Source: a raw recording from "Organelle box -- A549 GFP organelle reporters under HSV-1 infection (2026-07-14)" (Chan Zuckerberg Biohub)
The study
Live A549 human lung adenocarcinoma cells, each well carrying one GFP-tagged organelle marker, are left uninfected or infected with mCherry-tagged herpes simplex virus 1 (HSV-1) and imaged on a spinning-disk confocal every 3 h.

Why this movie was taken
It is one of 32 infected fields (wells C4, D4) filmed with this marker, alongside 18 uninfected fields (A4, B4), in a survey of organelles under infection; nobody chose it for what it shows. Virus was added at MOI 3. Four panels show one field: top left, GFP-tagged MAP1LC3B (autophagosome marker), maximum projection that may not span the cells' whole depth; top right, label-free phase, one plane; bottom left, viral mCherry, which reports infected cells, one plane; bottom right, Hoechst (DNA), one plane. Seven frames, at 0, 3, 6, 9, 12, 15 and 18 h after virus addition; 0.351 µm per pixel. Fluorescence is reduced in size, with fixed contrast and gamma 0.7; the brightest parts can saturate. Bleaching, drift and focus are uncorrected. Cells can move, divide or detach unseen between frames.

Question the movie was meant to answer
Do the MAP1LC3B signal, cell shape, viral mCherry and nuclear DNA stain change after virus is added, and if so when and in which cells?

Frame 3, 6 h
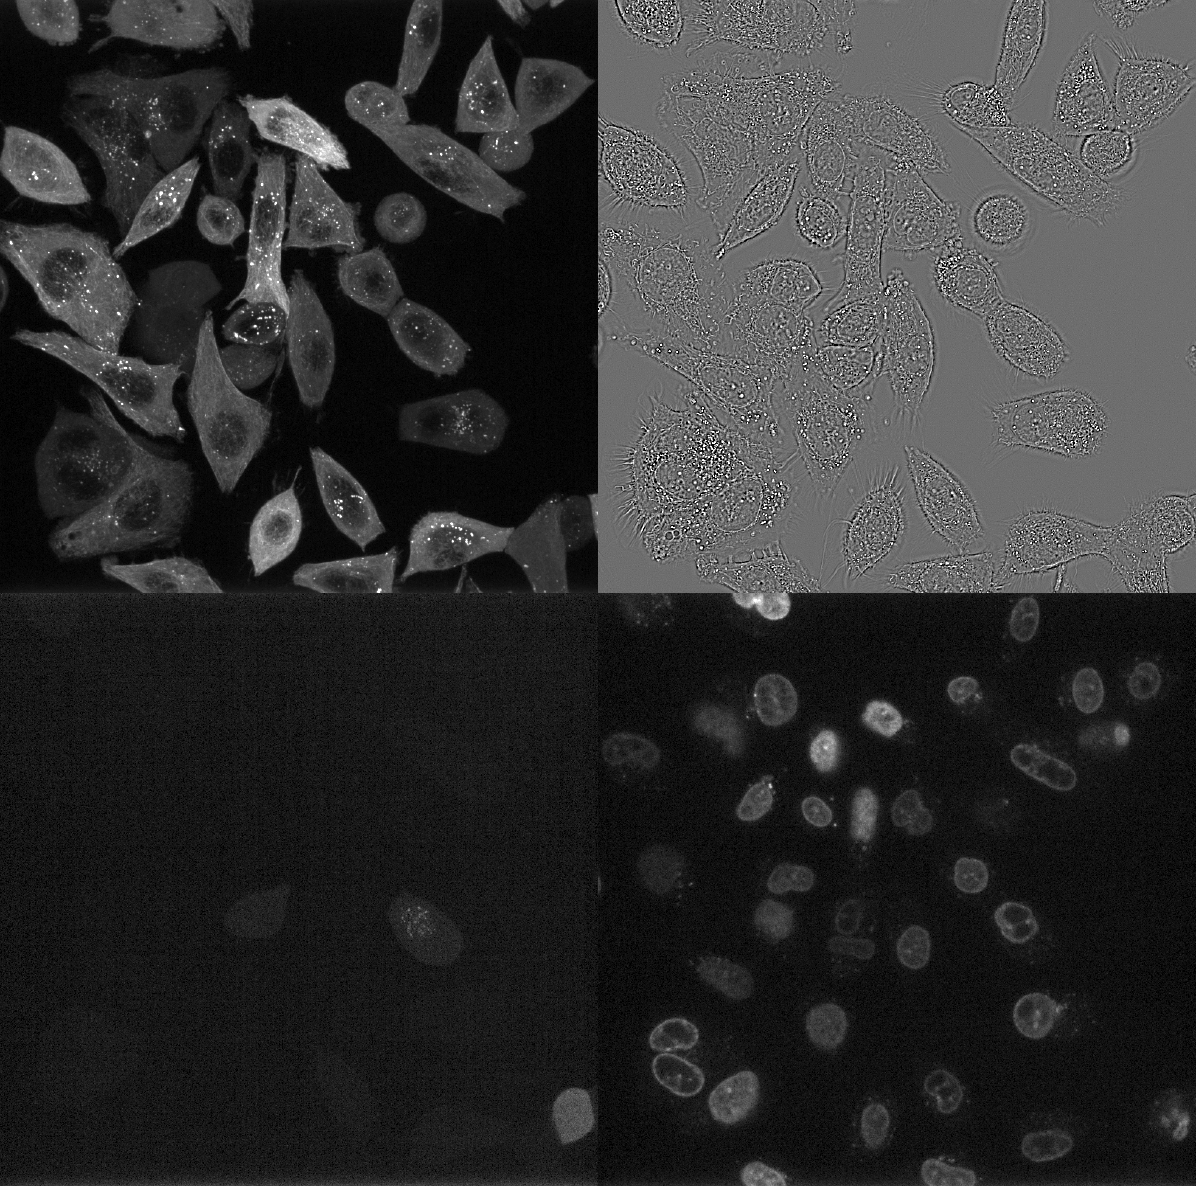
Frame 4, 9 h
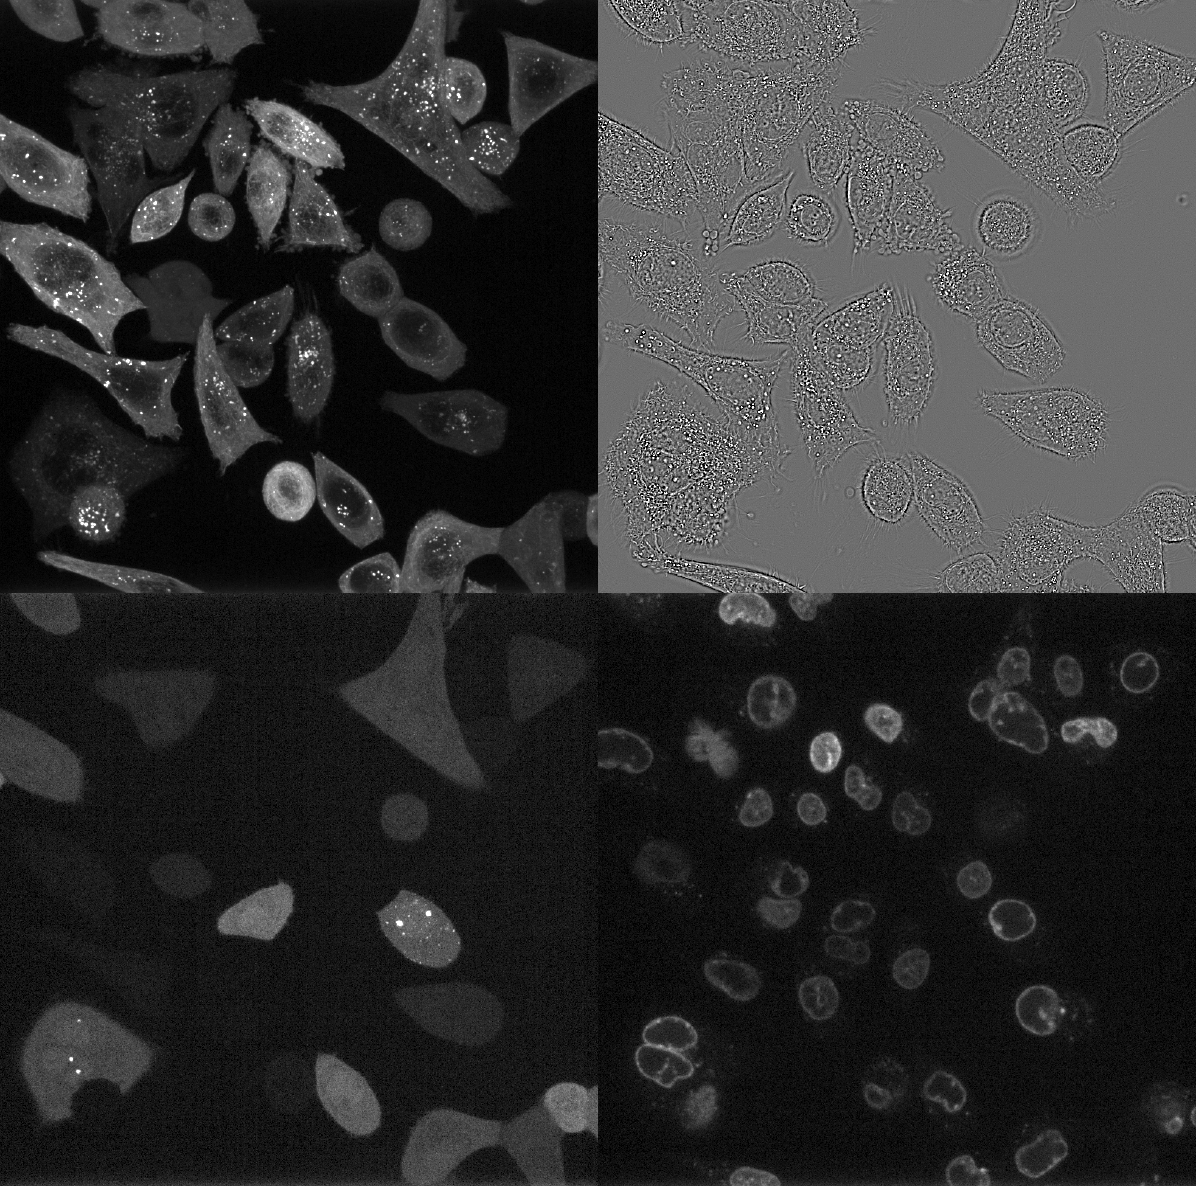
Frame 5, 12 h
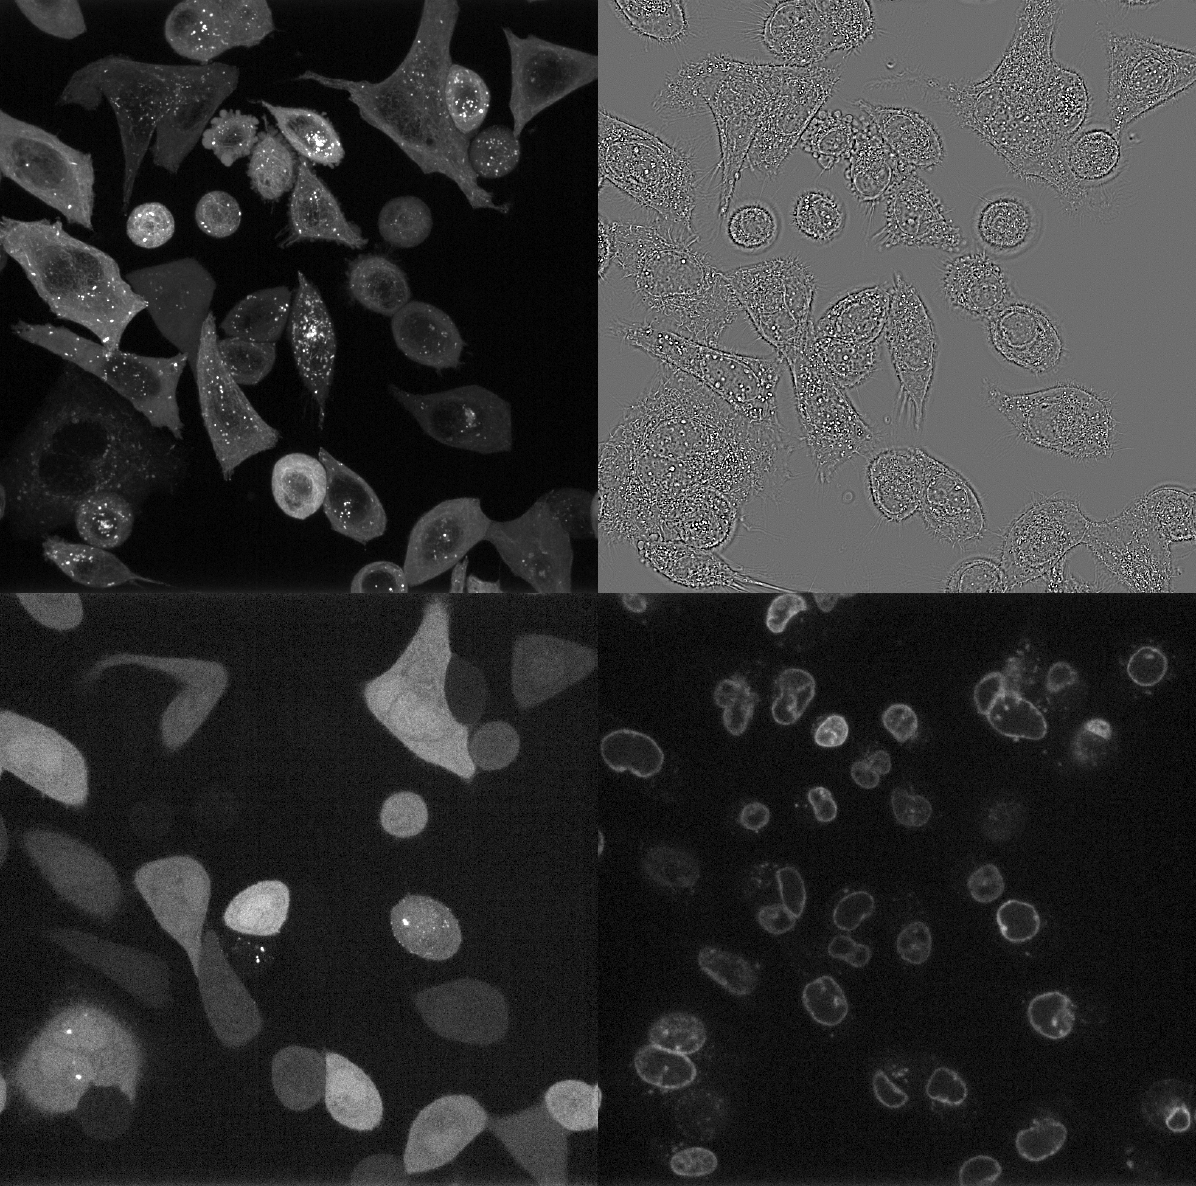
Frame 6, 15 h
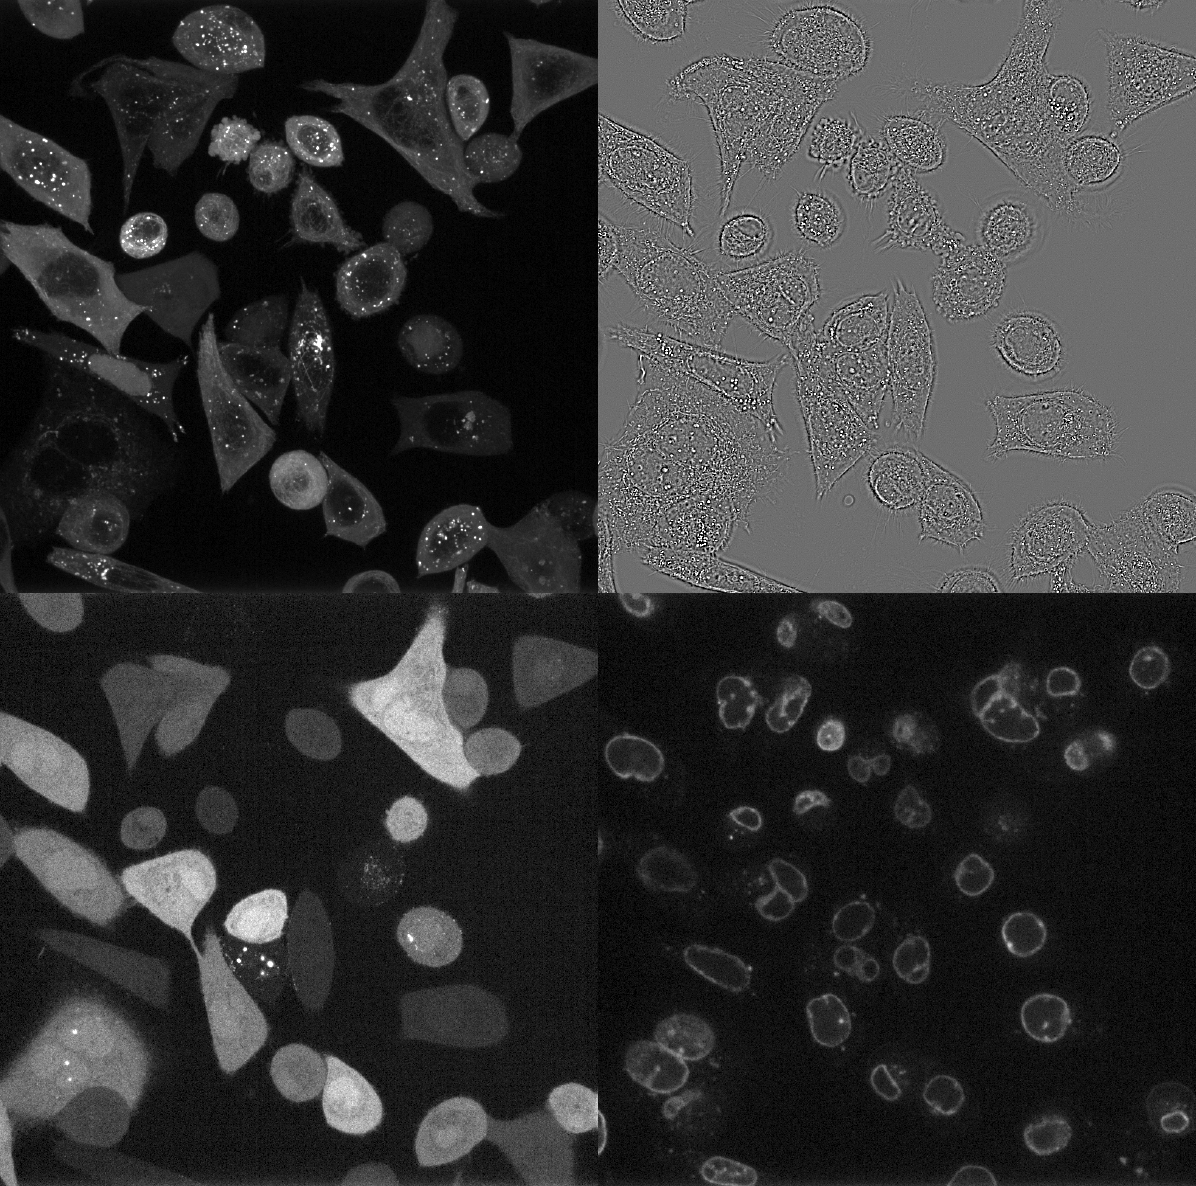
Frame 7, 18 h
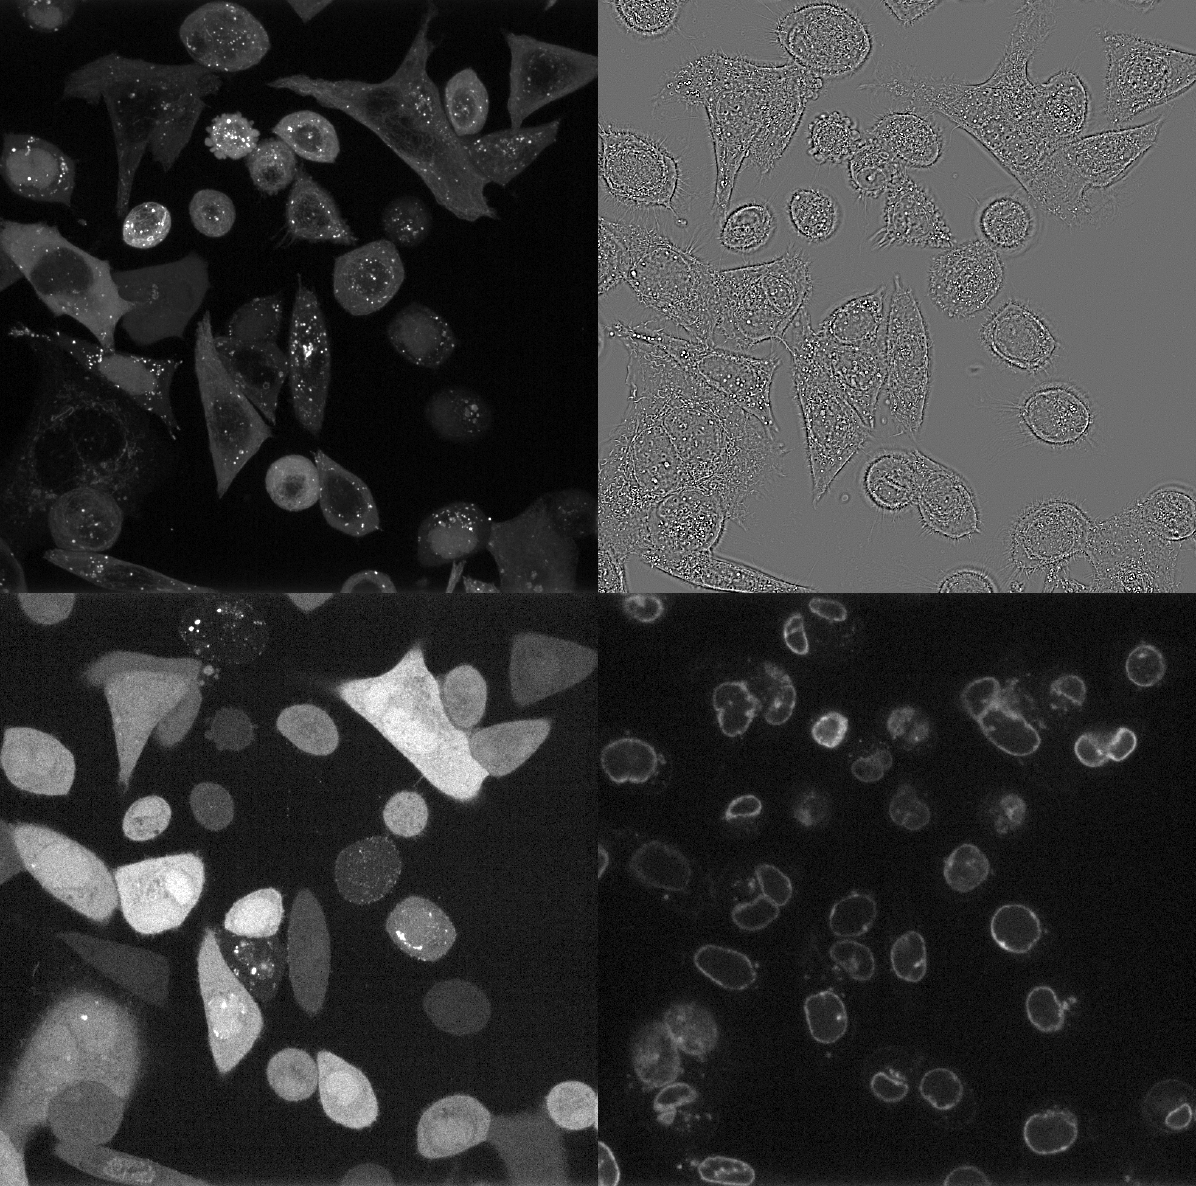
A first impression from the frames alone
Two kinds of viral mCherry pattern: a minority of cells show dots with almost no diffuse signal. Seen: the cell below the bright oval one has bright dots on a nearly dark body at 12, 15 and 18 h. The pair cell's partner joins at 15 h and the top cell is obvious by 18 h, while most positive cells are diffuse with no dots. The pair cell and large lower-left cell show both. The dot cell stays nearly free of diffuse signal for 6 h, so this is hard to explain as a brief stage. Inference: two reporter forms (a particle-associated fusion and a soluble or cleaved tag, or a mixed stock) would give dot-only, diffuse-only and doubly infected mixed cells. Nuclear aggregates of a capsid tag or different infection stages remain possible. In the long central cell nuclear spots follow diffuse signal, which favours stage or aggregation there.

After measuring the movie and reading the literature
A minority of infected cells show viral dots
In 12 of 89 tracked infected nuclei the red viral label formed dots while the even red glow was still weak, but only 3 of those nuclei (2 cells, one movie) had dots before any measurable glow, and every dot cell ended up glowing too.

Virally encoded mCherry does not look the same in every HSV-1-infected A549 cell. Most fill evenly; a minority carry dots. In the cell below the bright oval, four bright nuclear dots appear at 12 h over a cytoplasm at background. Dots sit in Hoechst-poor nuclear areas, later also in the cytoplasm and at the edge, and mostly miss LC3 (by eye). No dot appeared in 368 uninfected nucleus-frames.

The evidence against separate cell classes comes first. The key cell's cytoplasm rises to about 40 at 15 h and 60 at 18 h, with a sharp edge, so it is not dark for six hours. Of 89 tracked nuclei with a visible onset, 12 had dots at low diffuse signal, in all four infected fields. But only 3 of those 12, in two cells of the main movie, had any dots before nuclear or surrounding signal left the uninfected range, and those were few and mostly weak; in one nucleus diffuse came first. All 12 had diffuse signal at the end. Their first diffuse step was no different from other cells (p=0.22). The reader's refutation criterion, conversion, is largely met, though co-infection could also produce it.

A simple obligatory dot stage is not shown either. At matched low diffuse signal, 127 of 144 nucleus-frames lacked dots, and eight dim nuclei followed over two or more frame steps never showed any. Planted spots of 300 were found in 53 of 55 nuclei below 300 diffuse, but spots of 150 in only 9 of 55, and even large ones were mostly missed in bright nuclei.

Could the data handling make this? mCherry is a single plane, not a projection, so dots are not stacked from depth, but dots above or below the plane are missed, and a cell leaving focus could look dim. Gamma and saturation hide dots in bright cells and so inflate the diffuse-only class. Three-hour sampling hides the order of events. None of these creates dots in infected cells only. LC3 is a projection, so its overlap is approximate.

Seen: variable balance of dotted and soluble mCherry. Untested: why. One virus with stage or cell variation is slightly favoured (0.45) over a mixed stock (0.33); the record does not name the tag. The nearest opened paper, PMC3116869, made these patterns on purpose with two pseudorabies viruses; VP26-tagged HSV-1 gives nuclear dots (PMC3432071). What remains new is a description of this unnamed reporter. Practical point: 'mCherry fills infected cells' is incomplete. Sequencing and plaque purification would decide.

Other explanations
1. Mixed stock: a particle-associated fusion plus a virus giving soluble mCherry (about 0.33). For: dot-rich and dot-free cells coexist at the same diffuse level; a deliberate PRV mixture gives the same patterns (PMC3116869); tagged VP26 stocks can revert (PMC5977239). Against: no nucleus stayed pure-dot (0 of 12), dots precede diffuse in only 2 cells, and no sequence exists. Co-infection or later infection could explain the conversion, so not excluded.
2. One virus with a fusion partly cleaved to soluble mCherry, or carrying two reporters (about 0.12). For: gives dots plus diffuse in one cell. Against: needs large variation in the ratio; a constitutive soluble reporter should precede dots.
3. Dots are autophagosomes, lysosomes or engulfed debris (about 0.07). For: one rounded LC3-crowded D_4_5 cell has some overlap. Against: many dots are nuclear and few overlap LC3; only by eye, and LC3 is a projection while mCherry is one plane.
4. Noise, autofluorescence or saturation (about 0.03). Against: none in 368 uninfected nucleus-frames; dots persist over frames; saturated pixels are 3% or less of dot-nucleus regions.

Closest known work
NEAREST: PMC3116869 (passages read): two PRV recombinants, one VP26-mRFP (nuclear then cytoplasmic puncta) and one soluble reporter filling the cell, gave dot-only, filled and dual cells. Same trio of patterns; differs in that the mixture was deliberate, in neurons, with another virus.
PMC3432071 (passages read): HSV-1 VP26 fusions give single, grainy or aggregated nuclei changing with time, plus cytoplasmic capsids. Similar dots; no diffuse-only class in the passages read.
PMC5977239 (passages read): says tagged VP26 viruses aggregate and some revert to non-fluorescent virus; not to free fluorescent protein.
PMC5161387 (passages read): mean 3.4 replicating parental genomes per Vero cell at MOI 10; makes segregation of two forms plausible; not dots.
PMC4431828 (passages read): VZV fusion viruses give both diffuse signal and puncta in axons; differs in protein transfer by fusion.
PMC7948757 (passages read): stages of HSV-1 infection from other tags. PMC4664988 (passages read): review of tagged alphaherpesviruses.
LEFT AS NEW: only the description of this unnamed mCherry HSV-1 in A549 cells, with dot-rich and dot-free cells side by side.

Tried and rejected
Corrected on re-checking: an earlier draft let '12 of 89' stand for dots before glow; a check shows that holds for 3 nuclei (2 cells). Low-diffuse dot count corrected to 17 of 144 and planted-spot recovery above 500 to 0 of 7.
Independence of dot and diffuse classes at the last frame: dots in 1 of 12 diffuse-negative and 18 of 135 diffuse-positive nuclei; the single 'diffuse-negative' case (main 310,219) has dots only outside the nucleus and is probably spill, so there is no power.
Slower diffuse growth in dot cells: not supported (p=0.22), and selecting on low diffuse biases the comparison.
Glare from neighbours: rejected by cell-edge profiles, but the surround ring in a check can include neighbours or empty space.
Spot calls at edges of saturated cells (e.g. main 254,324) are not used as evidence. One uninfected nucleus-frame of 368 exceeded the diffuse threshold of 25. Automatic nuclear tracks were not all checked by eye. Six-frame movies have unstated times; frame order only.

